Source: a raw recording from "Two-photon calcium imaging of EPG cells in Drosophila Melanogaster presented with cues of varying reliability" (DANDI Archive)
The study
The authors image EPG neurons, the head-direction (compass) cells of the Drosophila central complex, in head-fixed flies walking on an air-supported ball, with a visual stripe and/or wind as direction cues. They ask how cue reliability shapes the head-direction signal, and how cues are combined and learned.

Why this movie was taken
It is one of several open-loop recordings, in which a bright stripe rotates around the fly regardless of its turns; other recordings use closed loop. The fly is an adult female (fly 30, 60D05/GCaMP7f). The protocerebral bridge runs across the frame; each half maps the full circle of directions. GCaMP7f brightens with calcium, a proxy for activity. Top: fluorescence, mean of 12 planes. Bottom: same view, rise above each pixel's 20th percentile in this clip, more smoothed; leftover brain movement also shows there. 138 frames, 0 to 29.88 s, about 0.22 s apart, two volumes averaged per frame; rotated, possibly mirrored; rigid in-plane motion correction; bleaching uncorrected. Scale, and stripe speed, direction and position, are not recorded. Ball heading was logged to 27 s: cumulative turning went from 0 to -499 degrees, with pauses and reversals. The recording was not chosen for what it shows.

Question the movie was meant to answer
How is EPG activity distributed along the bridge while the stripe rotates independently of the fly, and does that distribution change over time?

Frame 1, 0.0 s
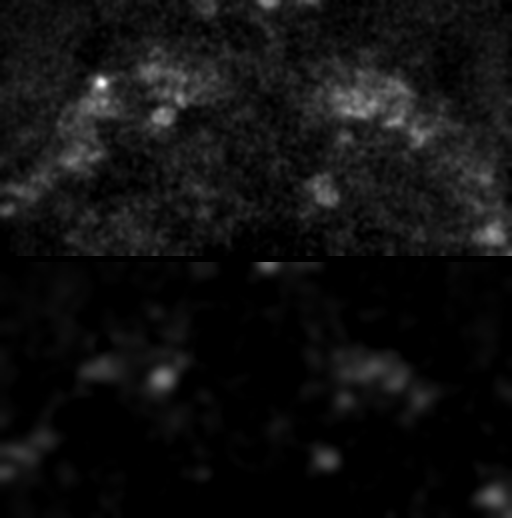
The EPG neurons are the fly's compass. From other work, each receives input in a wedge of the ellipsoid body and sends its axon to one glomerulus of the protocerebral bridge. Local excitation and broad inhibition hold a single bump of activity in the ring, which the bridge shows twice, once per half. Turning signals, via PEN neurons, push the bump around, while visual ring neurons anchor it to cues through plastic inhibitory synapses. Here the stripe rotates regardless of the fly's turns, so those two inputs should disagree, and the bump could follow the stripe, follow self-motion, or compromise.

At the start, activity is uneven but not one clean pair of bumps. In the half shown at right (true side unknown), calcium is raised across a broad stretch of inner to middle glomeruli. The other half is weaker, with modest rises partway along the arm. The strand running beyond that arm's outer end and the compact round signals below the bridge and by the right outer tip are probably neurites and cell bodies, caught because this first volume sits at a slightly different depth; I would not read them as heading. One frame cannot give direction of movement or show which cue dominates.

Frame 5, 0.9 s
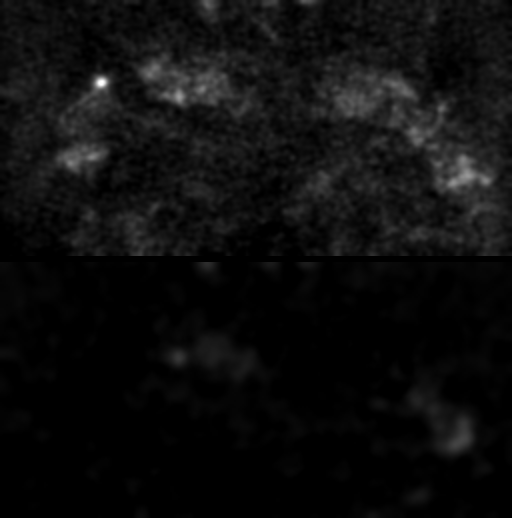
The compass bump is moving along the bridge. From 0.2 to 0.9 s, calcium in the half at right moves outward: the inner glomeruli fade to baseline, the middle ones follow, then an outer cluster becomes the strongest. In the other half, a weaker rise drifts inward toward the midline. Both copies therefore travel the same way along the bridge, as expected when one ring bump rotates and EPG axons relay it to both halves. The left shift is smaller and less certain, and the whole signal is still dim.

PEN turning input or the moving stripe could drive this shift. The bump covers roughly 70 degrees of the map in 0.7 s, while the ball log gives only about 3 degrees of turning in the first second. If the two clocks share a start, the fly's own turning is too slow to explain it, and the stripe is the likelier driver, although its position is not recorded.

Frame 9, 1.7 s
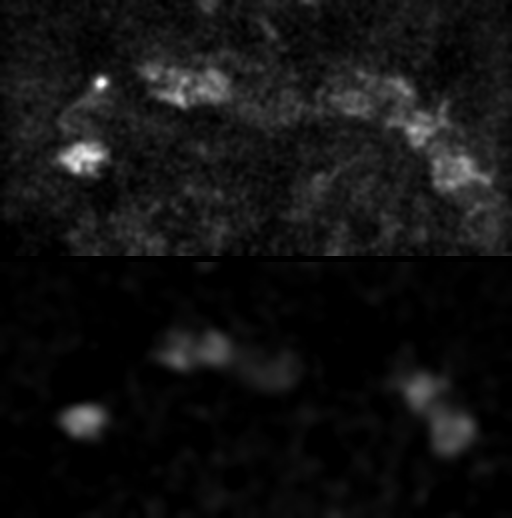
The compass has gained activity instead of continuing its sweep. By 1.7 s calcium is higher in both halves of the bridge: in the middle and outer glomeruli of the right half, and in a middle-to-inner stretch of the left. These two stretches lie about one half-bridge apart, so they are plausibly the two copies of one strengthened bump. The outward shift seen earlier has stalled; on the right, the balance tips inward at 1.3 s and then returns, too briefly to call a reversal.

The clearest new event is at the left arm's outer end, where calcium jumps between 1.3 and 1.5 s and stays high, while glomeruli near the midline rise faintly. Since each half maps a circle, its two ends encode neighbouring directions, so a broad bump reaching the inner end could reappear at the outer one. The outer signal is much stronger than the midline one, however, so a second activity peak is also possible. Stronger drive from walking, turning or the stripe could raise the activity; these frames do not distinguish them.

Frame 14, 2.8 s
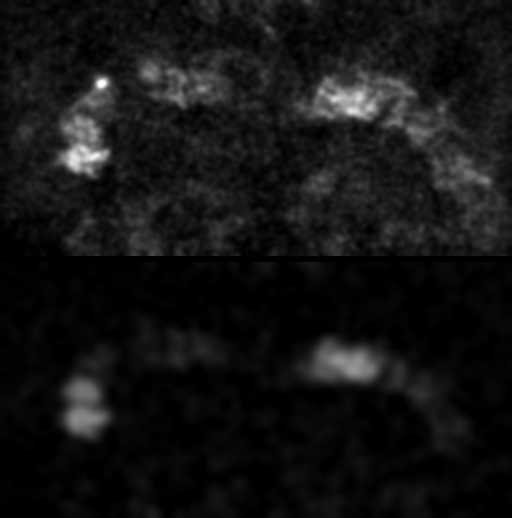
The compass bump has changed position, from the glomeruli active at 1.7 s to a new matched pair. Calcium falls in the middle and outer glomeruli of the right half and midway along the left arm. The right inner glomeruli take over between 2.0 and 2.2 s, as a second glomerulus joins the active one at the left outer end. By 2.4 s these two sites dominate. They lie about one half-bridge apart, as expected for two copies of one bump, so the left outer signal noted earlier now looks like an early part of this new bump.

The route is uncertain. The right outer glomeruli fade before the middle ones, suggesting inward travel, whereas the left outer activity spreads inward from the tip, favouring wraparound the other way. A jump also fits: old and new sites overlap, and mutual inhibition would probably let one win. After 2.4 s the bump largely holds, broadening slightly outward on the right. Stripe or turning input could have driven the change.

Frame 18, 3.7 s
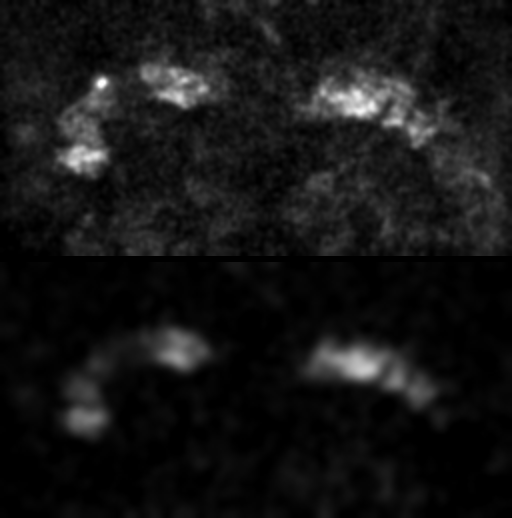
The compass bump is widening rather than moving cleanly: EPG activity recruits new glomeruli without leaving the old ones. In the right half, inner glomeruli stay strong while calcium spreads outward to a neighbour by 3.1 s and to another by 3.7 s; the weak outer tail fades early on. In the left half, the outer pair dims by 3.1 to 3.3 s while intermediate glomeruli rise faintly, then a stretch farther in climbs steeply from 3.3 to 3.7 s. The newly active sites are roughly matched copies, and both shifts run the same way along the bridge.

A simple sweep does not fit, because the outermost left glomerulus rises again by 3.7 s, to about twice its 3.3 s level. That renewed rise cannot be GCaMP7f decay, so the old direction may still be driven, although its copy at the inner edge of the right half rises only slightly. My suggestion that inhibition lets one site win now looks too simple, since two sites coexist on the left. The ball log shows a turn of about 55 degrees between 3 and 4 s, so conflicting stripe and self-motion inputs could support both, but so could a briefly broad bump.

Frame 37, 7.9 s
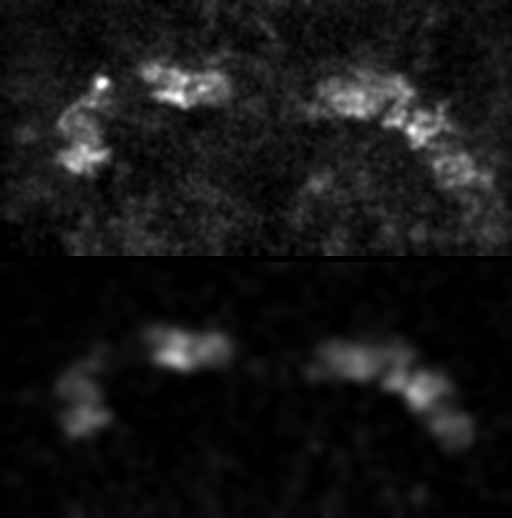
The compass bump makes about one full circuit of the heading map. From 3.7 to 5.0 s, EPG activity runs outward along the right half and peaks in its outer glomeruli, while the matching left activity drifts toward the midline. By 5.7 s the left outer tip is strong, and by 6.1 s the right inner glomeruli have replaced the outer ones, so both copies wrap round. The bump then slows to about half its average speed until about 7.2 s. By 7.6 s it has spread outward again, much as at 3.7 s.

This makes wraparound the better reading of the 2.0 to 2.4 s change. It also makes the two left sites at 3.7 s more likely a broad bump in passage than lasting competition, since activity then moved on in one direction.

One circuit in 3.9 s averages some 92 degrees per second. The ball log gives about 30 degrees per second of net turning over the same seconds, and between 4 and 5 s the fly turned the other way without the bump reversing. That favours drive from the rotating stripe, though stripe speed is unknown.

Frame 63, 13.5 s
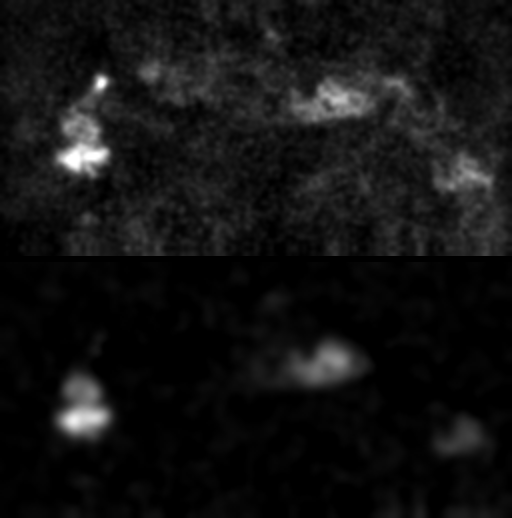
The EPG compass keeps circulating in the same direction, through about one and a half laps. From 7.9 s the right copy moves into the outer glomeruli and the left one toward the midline; by 9.6 s both have wrapped to the left outer and right inner glomeruli. Another lap follows, and by 13.5 s those glomeruli are active again in nearly the same pattern as at 9.6 s, 3.9 s earlier. Such regularity strengthens the case for stripe drive. The ball log gives about 20 degrees per second of net turning here, against nearly 100 for the bump, and the fly reversed its turning near 8 to 9 and 12 to 13 s while the bump did not.

The pace of this lap is nearly even. Activity stays in the right inner glomeruli until about 11.6 s, but its centre advances at some 80 degrees per second, so this is mostly a broad bump crossing a long stretch of bridge, not a real pause.

Wraparound is gradual: at 12.6 s the left outer tip rises while faint activity persists near the midline. That inequality recurs within an ordinary lap, so the 1.7 s mismatch is weak evidence for a second peak.

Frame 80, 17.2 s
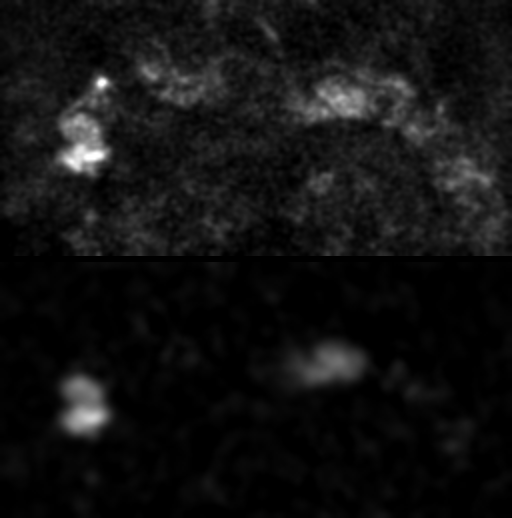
The compass completes another lap in the same direction, in slightly under 3.7 s: at 17.2 s the bump is back in the left outer and right inner glomeruli, a little further along than at 13.5 s. The ball log shows almost no turning from 14 to 17 s (about 2 degrees), so the fly's own turning can hardly drive this lap; the stripe remains the best candidate.

The pace is now clearly uneven. From 14.2 to 15.3 s the bump nearly stops in the right inner glomeruli, advancing only about 25 degrees per second, then races to the outer end by 15.9 s and makes up the time. The bump also dims: in the right outer glomeruli at 15.9 to 16.4 s it reaches less than half its height in the three previous laps. In other work EPG bumps strengthen with rotational speed (PMC12724720), so the halt in turning may have lowered the gain; forward walking is not recorded.

From 15.0 s the left outermost glomerulus rises again while activity spreads inward, as at 3.7 s. Decay cannot produce a rise, but with so little turning self-motion is a poor explanation. Weak visual drive that lets two directions coexist, or a slight tissue shift near 15.5 s, could contribute.

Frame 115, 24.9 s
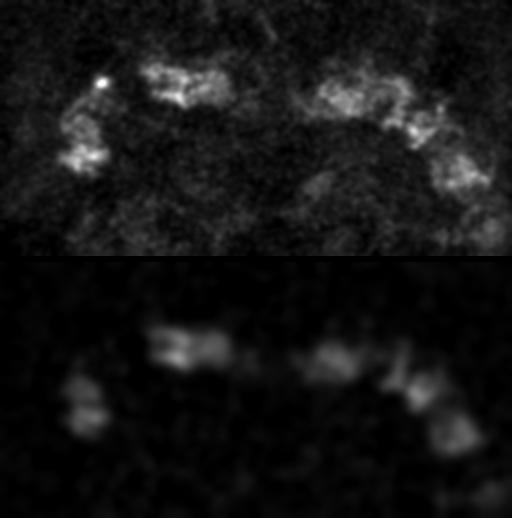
The EPG compass still circulates in the same direction, but ends this interval broad instead of in one clean matched pair. After running to the right outer glomeruli by 19.5 s, at full strength again after the weak pass near 16 s, it returns to the left outer and right inner glomeruli at about 21.0 s, 3.7 s after the previous return. It slows a little there, strongest on the right at 21.6 to 22.0 s, then runs outward to the right outer glomeruli by 23.6 s while the left copy drifts toward the midline.

At 24.4 s the left outer tip rises, as in ordinary wraparound. At 24.6 s, however, the left middle and right middle glomeruli, which the bump had been leaving, rise again as a matched pair, and by 24.9 s the left outer and right inner pair has risen too while the right outer signal weakens. Decay cannot make the abandoned pair rise, so the ring probably held two directions at once for a few tenths of a second. The ball log shows only about 7 degrees of turning from 23 to 25 s, which makes self-motion an unlikely cause. The tissue around the bridge also shifts slightly at about 23.3 to 24.4 s and returns by 24.6 s, so a depth change may contribute.

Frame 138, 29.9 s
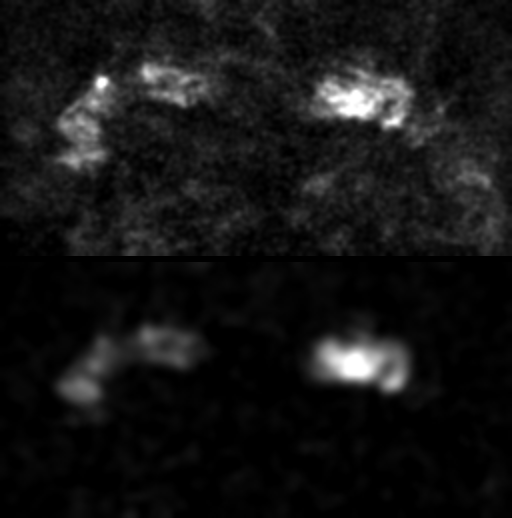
The EPG compass gathers back into a matched pair and completes another lap in the same direction. By 25.3 s the broad activity of 24.9 s has given way to a strong pair in the left outer and right inner glomeruli, which by 26.2 s has moved on to the left middle and the right inner to middle ones. The right copy then runs outward while the left drifts toward the midline. The right inner glomeruli switch on at 24.9 s and again at 28.7 s, 3.8 s apart. That the rhythm survived the broad episode favours an external pacemaker, probably the stripe, though ball heading stops at 27 s.

The bump now slows in the right outer glomeruli from 27.5 to 28.6 s, so slowing is not confined to the right inner ones. At 28.1 s the left middle and right middle glomeruli rise slightly again, a milder version of the step back at 24.6 s, this time with the surrounding tissue steady. The left outer tip climbs by 28.4 s, then the left outer and right inner pair takes over within about 0.4 s, a jump of some 100 degrees. Perhaps ring inhibition holds the bump until stripe input overcomes it. The right outer calcium falls almost to baseline in that time, about as fast as GCaMP7f can report (half-decay near 0.28 s in fly visual neurons, PMC10060165), so those neurons probably stopped firing abruptly.

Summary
EPG neurons hold the fly's heading as one activity bump in the ellipsoid body, and their axons copy it into both halves of the bridge. A faint matched pair already moves along the bridge from 0.2 to 0.9 s, stalls from 1.3 to 2.0 s, and then jumps to the left outer and right inner glomeruli by 2.4 s. From there the bump circulates in one direction to the end. The right copy runs outward and the left toward the midline, each wrapping round at its end.

The right inner glomeruli switch on at about 2.2, 5.9, 9.6, 13.5, 17.2, 21.0, 24.9 and 28.7 s. That is seven laps averaging 3.8 s (range about 3.7 to 3.9), or about 95 degrees per second. The bump stays mostly within some 45 degrees of steady rotation, so the unevenness lies within laps and is made up. The compass turned about 2,500 degrees in those laps, while the fly's net turning to 27 s was 499. The fly hardly turned between 14 and 18 s (8 degrees), yet the bump made a full lap. An external drive, most likely the stripe acting through visual ring neurons, therefore dominated self-motion. The bump was sometimes broad (3.7, 7.6, 24.6 s) but recovered.

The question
Largely answered. EPG activity forms two copies of one bump about half a bridge apart, clearest near 17.7 s in the left outer and right inner glomeruli. The distribution changes continually: it shifts to the right middle and outer glomeruli, returns every 3.8 s, and alternates between narrow (17.7 s) and broad (7.6, 24.6 s), from 2.2 s to the end.

The movie does not record the stripe, so its control is inferred. Other recordings support it. Open-loop laps last 3.9 s in one recording of another fly and 1.9 s in others of both flies, as if two stripe speeds were used. In that other fly laps continued, dimmer, through some ten seconds without turning. This fly's closed-loop recording shows no such laps. An offset between bump and stripe still cannot be measured, and ball and imaging clocks are assumed to share a start.

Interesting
1. The bump spends about 22% of its time in the eighth of the map at the left outer and right inner glomeruli (12.5% if even). It nearly stops there at 14.2 to 15.3 s, then catches up; it also slows in the right outer ones from 27.5 s. Visual anchoring may be uneven across directions. Confidence is moderate, because the map was calibrated from this movie's own timing. Reversing the stripe would help: pauses at the same glomeruli would suggest a circuit or imaging cause, and aligning to stripe position would test a visual one.

2. At 24.6 s, and more weakly at 28.1 s, a matched pair the bump was leaving rises again before the bump jumps ahead, and the left outermost glomerulus rises again mid-lap at 3.7 and 15.0 s. Two directions may briefly coexist in the ring. Logged turning was nearly zero near 15 and 24.6 s, so turning is a poor explanation there. Confidence is low to moderate, because small tissue shifts accompany two of these moments. One could image a calcium-independent reference and silence PEN neurons.

3. Bump strength varies while lap timing does not. The first pass through the right inner glomeruli (2.2 to 4.2 s) is weaker than later ones, and the right outer pass near 16 s, when the fly had stopped turning, is less than half as strong as its neighbours. EPG bumps strengthen with rotational speed in other work (PMC12724720), and this fly's bridge is almost silent in closed loop until it moves. Confidence in the dimming is good, but its cause is uncertain: the brain was still settling in the first two seconds, and the bump stayed strong at 23 to 25 s with little turning. Repeated stripe onsets with walking speed and a depth reference would test it.

